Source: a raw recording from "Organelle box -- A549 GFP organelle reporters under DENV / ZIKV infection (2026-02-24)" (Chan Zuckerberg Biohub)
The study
Live A549 human lung adenocarcinoma cells, each well carrying one GFP-tagged organelle marker, are imaged in 3D every 6 h on a spinning-disk confocal, either uninfected (two replicate wells) or with Dengue or Zika virus. Virus dose is not given.

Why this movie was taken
It is one of 9 fields of the Dengue well (C4) with this marker, part of a systematic collection comparing organelles across conditions; it was not chosen for what it shows. Left panel: GFP-tagged ATG101, a marker for autophagosome formation sites, as a maximum projection that may not span the cells' whole depth (gamma 0.7, fixed contrast, reduced in size; brightest parts can saturate). Right panel: label-free phase of the same field, one plane. 0.352 µm per pixel. There are only 4 frames, at 0, 6, 12 and 18 h after the first; filming began an unspecified few hours after virus was added. No channel reports which cells are infected. Cells can move, divide or detach unseen between frames. Bleaching, drift and focus are uncorrected.

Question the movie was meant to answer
Do the amount, pattern or position of the ATG101 signal, or the cells' shape and number, change over 18 h in the Dengue well, and does any change differ from Zika or uninfected wells?

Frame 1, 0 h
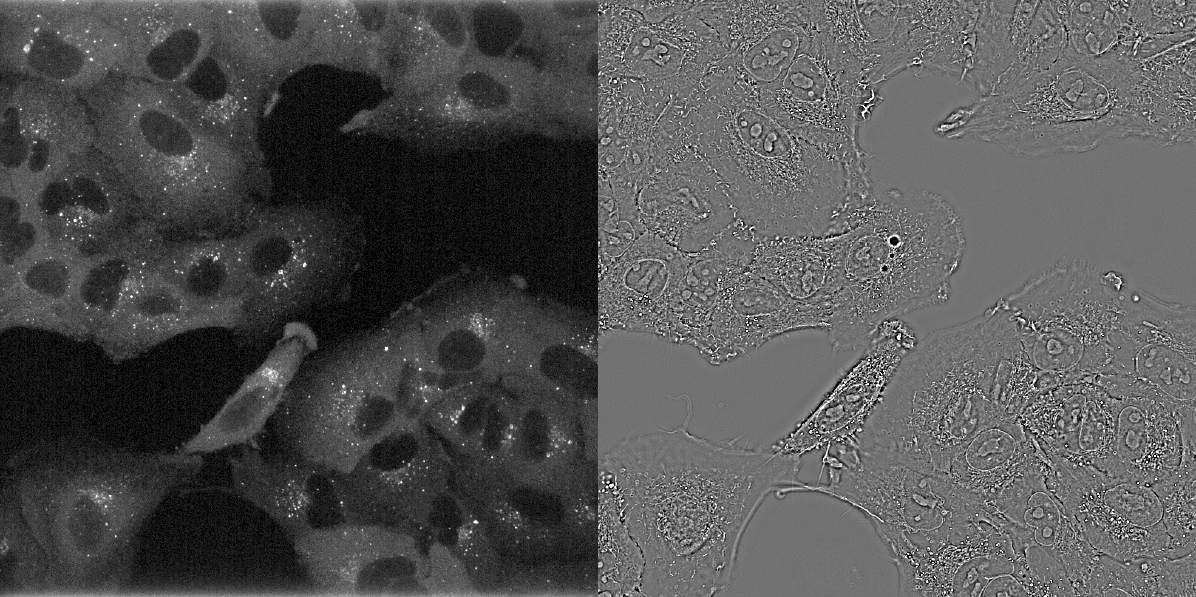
These A549 lung epithelial cells carry GFP-tagged ATG101, a subunit of the ULK1 kinase complex with ATG13 and FIP200. In other work, ATG101 stabilises ATG13, and the complex sits mostly in the cytosol until starvation or stress gathers it at ER-associated sites, where it starts autophagosome formation and then disperses within minutes. Dengue replicates on remodelled ER and is known to engage autophagy, including lipid-droplet turnover, while blocking some ER-phagy. The experiment asks whether infection shifts ATG101 between its cytosolic pool and these sites; frames 6 h apart sample the balance, not individual events.

At this first time point most ATG101 is spread through the cytosol and largely kept out of nuclei. Nearly every cell also holds small puncta, often gathered beside the nucleus, consistent with ongoing basal autophagy, though some could be tagged protein in aggregates or autofluorescent lysosomes. The cells look viable: they form flat islands with intact nuclei and nucleoli, and spread thin lamellae into the open spaces. One narrow, spindle-shaped cell between islands has a brighter cytosol and a compact juxtanuclear cluster, probably partly because it is thicker. Neither its shape nor its puncta identifies it as infected, and because virus was added hours earlier, this is not a pre-infection baseline.

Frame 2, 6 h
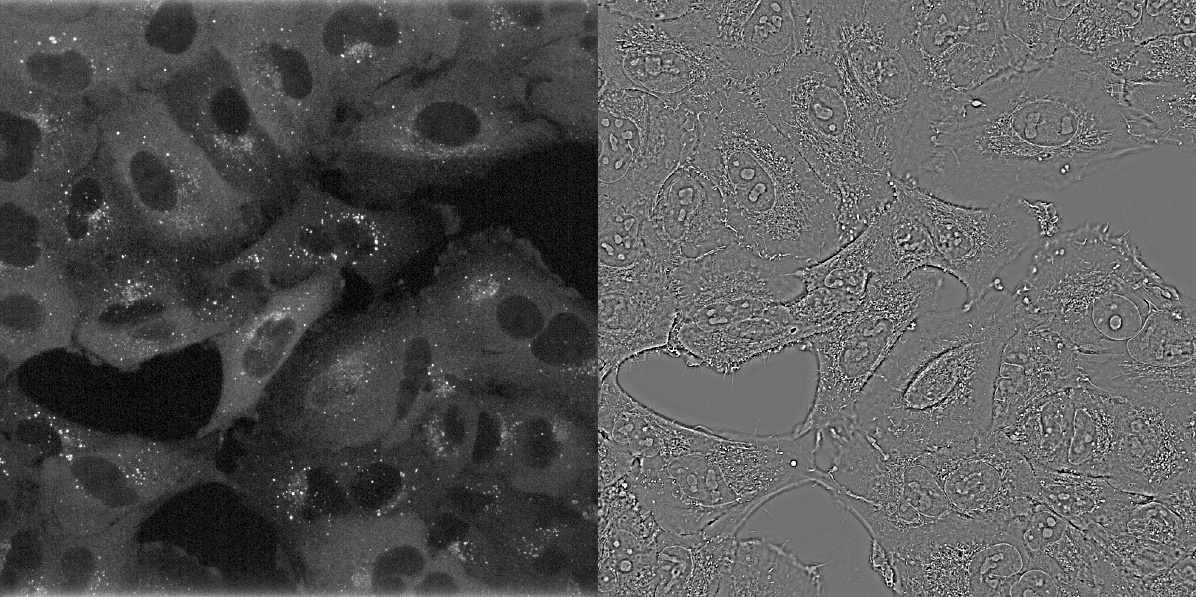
The A549 cells are spreading and migrating into the free space, so islands that were separate at 0 h now meet across most of the channel between them, and open space drops from about a fifth of the field to roughly 7%. The spindle-shaped cell, if it is the same one, has broadened and wedged against its neighbours, so its earlier shape was not a sign of dying. No widespread rounding or detachment is visible.

ATG101 keeps its overall balance: mostly cytosolic, with puncta near nuclei at nearly unchanged density per covered area. One cell or abutting pair at the junction stands out, with bright puncta ringing two closely apposed nuclear profiles. It may derive from the leading-edge cell that held coarse puncta at 0 h, but the 6 h gap prevents certain tracking, and binucleation, a recent division or a lobed nucleus are all possible. Its puncta could be initiation sites, persistent aggregates or lysosomal signal.

Nearby, a flat cell has a sharply edged oval nucleus in phase where ATG101 is only partly excluded. Its nuclear outline is still visible and a juxtanuclear cluster of puncta overlaps part of it, so cytosol projected over an interphase nucleus fits better than mitosis, when, in other work, autophagosome initiation is repressed [PMC7138195]. None of this is specific to Dengue.

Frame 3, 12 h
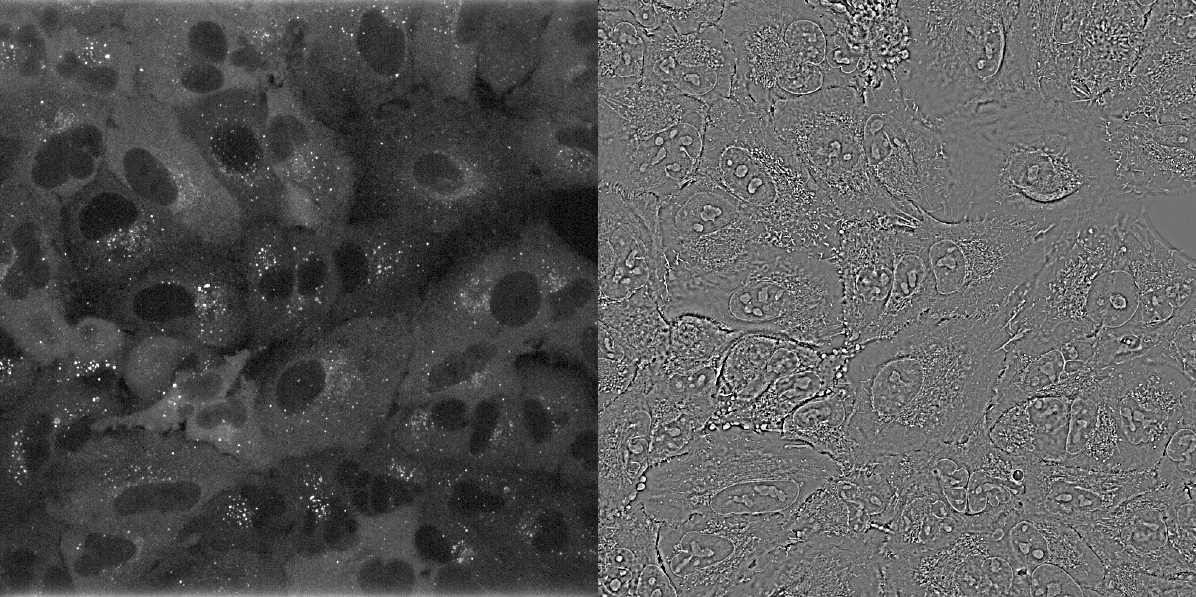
The A549 cells have closed the layer: both enclosed gaps have filled and only a sliver of open space remains at the right edge. This probably combines migration and spreading with some division. Where the larger gap was, compact cells with bright cytosol and thick, beaded phase borders now crowd together. One or two may derive from the former spindle-shaped cell, and their brightness may partly reflect thickness. A coarse, blebby cluster at the top edge could be a dying cell or debris, but there is no widespread loss.

ATG101 remains mainly cytosolic. The brightest juxtanuclear clusters are somewhat stronger than at 6 h in several cells, but puncta density over the whole layer has hardly changed. A few larger puncta look ring-like, perhaps tagged protein around vesicles or lysosomes. Crowding, medium depletion or infection could each contribute.

The flat cell with the partly masked nucleus at 6 h now probably shows one ATG101-excluding interphase nucleus, as expected if cytosol had overlain it. In a different cell at the upper right edge, phase shows a mass of short rods with no nuclear outline, while ATG101 is smooth, weakly excluded and nearly free of puncta. This could be a mitotic cell whose nuclear envelope has broken down, but the cell is not rounded and no chromosome-shaped ATG101 gap is seen, so organelle-rich cytoplasm over an out-of-plane nucleus is also possible.

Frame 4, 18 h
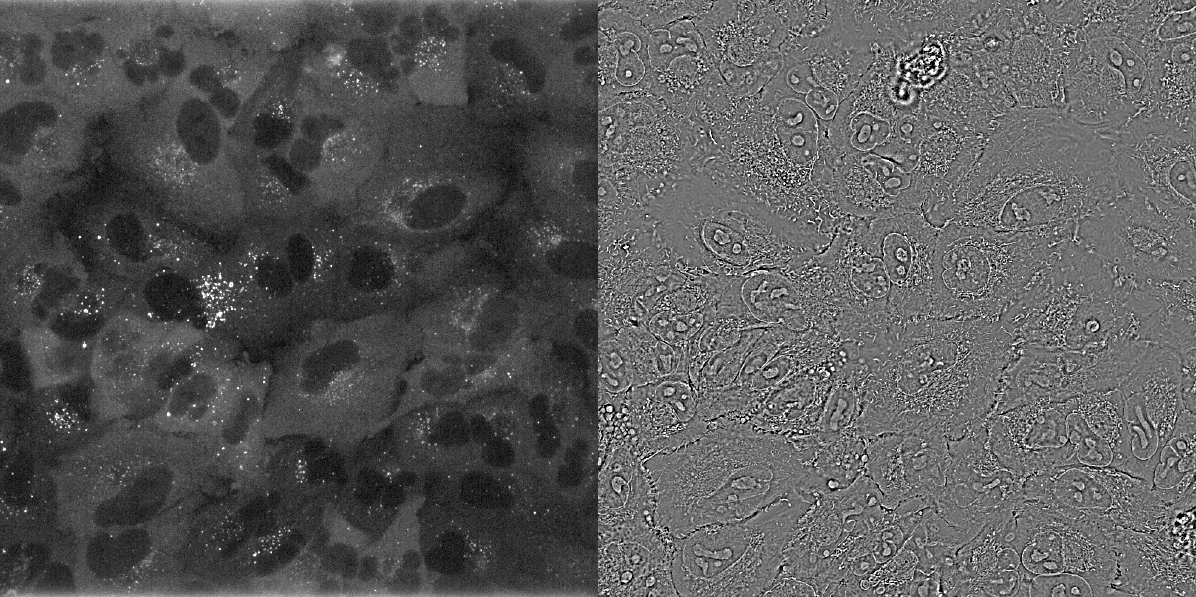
The A549 cells now hold a continuous layer, closing the last open sliver and rearranging within it. The compact cells in the former gap have flattened, with thinner phase borders and less contrast in cytosolic ATG101, supporting thickness as part of their earlier brightness. A refractile mass near the top, probably dead-cell remains, may be the condensed clump from 12 h, and another lies at the lower right; loss stays local.

The strongest ATG101 change is in one cell, probably the one with a juxtanuclear cluster at 12 h, whose puncta now carry about three times as much signal, a minimum because the brightest parts saturate. Repeated autophagosome initiation could do this, but a cluster persisting in place equally suits aggregates or lysosomal accumulation. Its cytosol was already rather dim, so recruitment from that pool is unproven. Beside it, the paired nuclei persist with puncta much as at 12 h, now mostly on the outer sides of the two nuclei, an arrangement that would suit two abutting daughter cells as well as one binucleate cell. Puncta density across the layer is unchanged, so this is not a field-wide shift.

Near the site of the possible mitotic cell, a cell now has an ordinary ATG101-excluding interphase nucleus. Whether it is the same cell is uncertain, and mitosis usually finishes well within 6 h, so this neither supports nor excludes division. Attributing any change to Dengue needs the uninfected and Zika wells.

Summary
ATG101 belongs to the ULK1 complex. In other work, this complex gathers from the cytosol at ER-associated sites to start autophagosomes; its partner ATG13 stays in a punctum for only about 3 min [PMC7138195]. Four frames 6 h apart therefore sample that balance and cannot follow single initiation events.

At 0 h the A549 cells form islands around open space, with ATG101 mostly cytosolic, largely excluded from nuclei and forming small, often juxtanuclear puncta. By 6 h the cells have spread and migrated until islands meet, and bright puncta ring one closely apposed pair of nuclear profiles. By 12 h the cells have filled both enclosed gaps, compact cells crowd the larger one, and several juxtanuclear clusters are somewhat brighter. By 18 h the layer is continuous and the compact cells have flattened. One cell with rather dim cytosol now holds a dense cluster with about three times its 12 h signal, while most cells keep their diffuse pool and modest puncta. Refractile, probably dead remains stay local. Layer closure is the dominant change; the ATG101 change is confined to a minority of cells.

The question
This movie answers partly. Cell arrangement clearly changes: open space falls from about 20% of the field at 0 h to 7% at 6 h, under 1% at 12 h and none at 18 h. Migration, spreading and division can all contribute; lobed nuclei prevented a reliable cell count. There is no widespread rounding or loss. The same closure occurs without virus: open space fell from about 30% to 3% and 7% in one field from each uninfected well, and from 16% to none in one Zika field, so it is not a Dengue effect.

ATG101 shows no field-wide change in amount or position. Detected puncta stay at about 14 per 1000 µm² of covered area in all four frames, and the typical signal rises only about 10%, no more than in the uninfected fields (12 to 20%). Puncta density over 18 h fell in both uninfected fields (13.9 to 12.8 and 12.4 to 9.6) and in two other Dengue fields (13.7 to 12.4 and 13.4 to 10.7), and rose slightly in the Zika field (15.3 to 16.9). The Dengue fields overlap the uninfected range of change, so no Dengue-specific shift is shown; the Zika difference rests on one field, and the fields began at different crowding. The dense cluster at 18 h is about 1.5 times stronger than any cluster in those comparison fields, but it is one cell. With no infection reporter, its cause cannot be assigned, and a change limited to infected cells could be diluted.

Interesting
1. Dense puncta in a dim-cytosol cell (12 and 18 h). ATG101 may be depleted into assemblies, or a low-expressing cell may hold aggregates or lysosomal signal. The pattern is clear in one cell; its cause is uncertain. Imaging every minute would separate transient initiation from persistent bodies; FIP200, WIPI2, LAMP1 and viral-antigen staining would identify them.

2. Clustered or lobed nuclear profiles in several cells, conspicuous at 12 and 18 h but already present at 0 h. They also occur in both uninfected wells and the Zika well, so they are not specific to Dengue. They could reflect failed cytokinesis, mitotic errors common in cancer lines, or overlapping neighbours. I am moderately sure of the shapes, not of an increase. DNA and membrane labels in 3D, counted across conditions, would test this.

3. A cell with no visible nuclear outline, weak ATG101 exclusion and few puncta (upper right, 12 h). It could be in mitosis, when initiation is repressed in other work [PMC7138195]. A metaphase cell in another field of this well also has smooth ATG101 and few puncta, but shows a clear dark chromosome plate that this cell lacks. Organelle-rich cytoplasm over an out-of-plane nucleus is the alternative; confidence is low. The masked nucleus at 6 h kept its outline and was probably in interphase. DNA and lamin markers imaged every few minutes would decide.

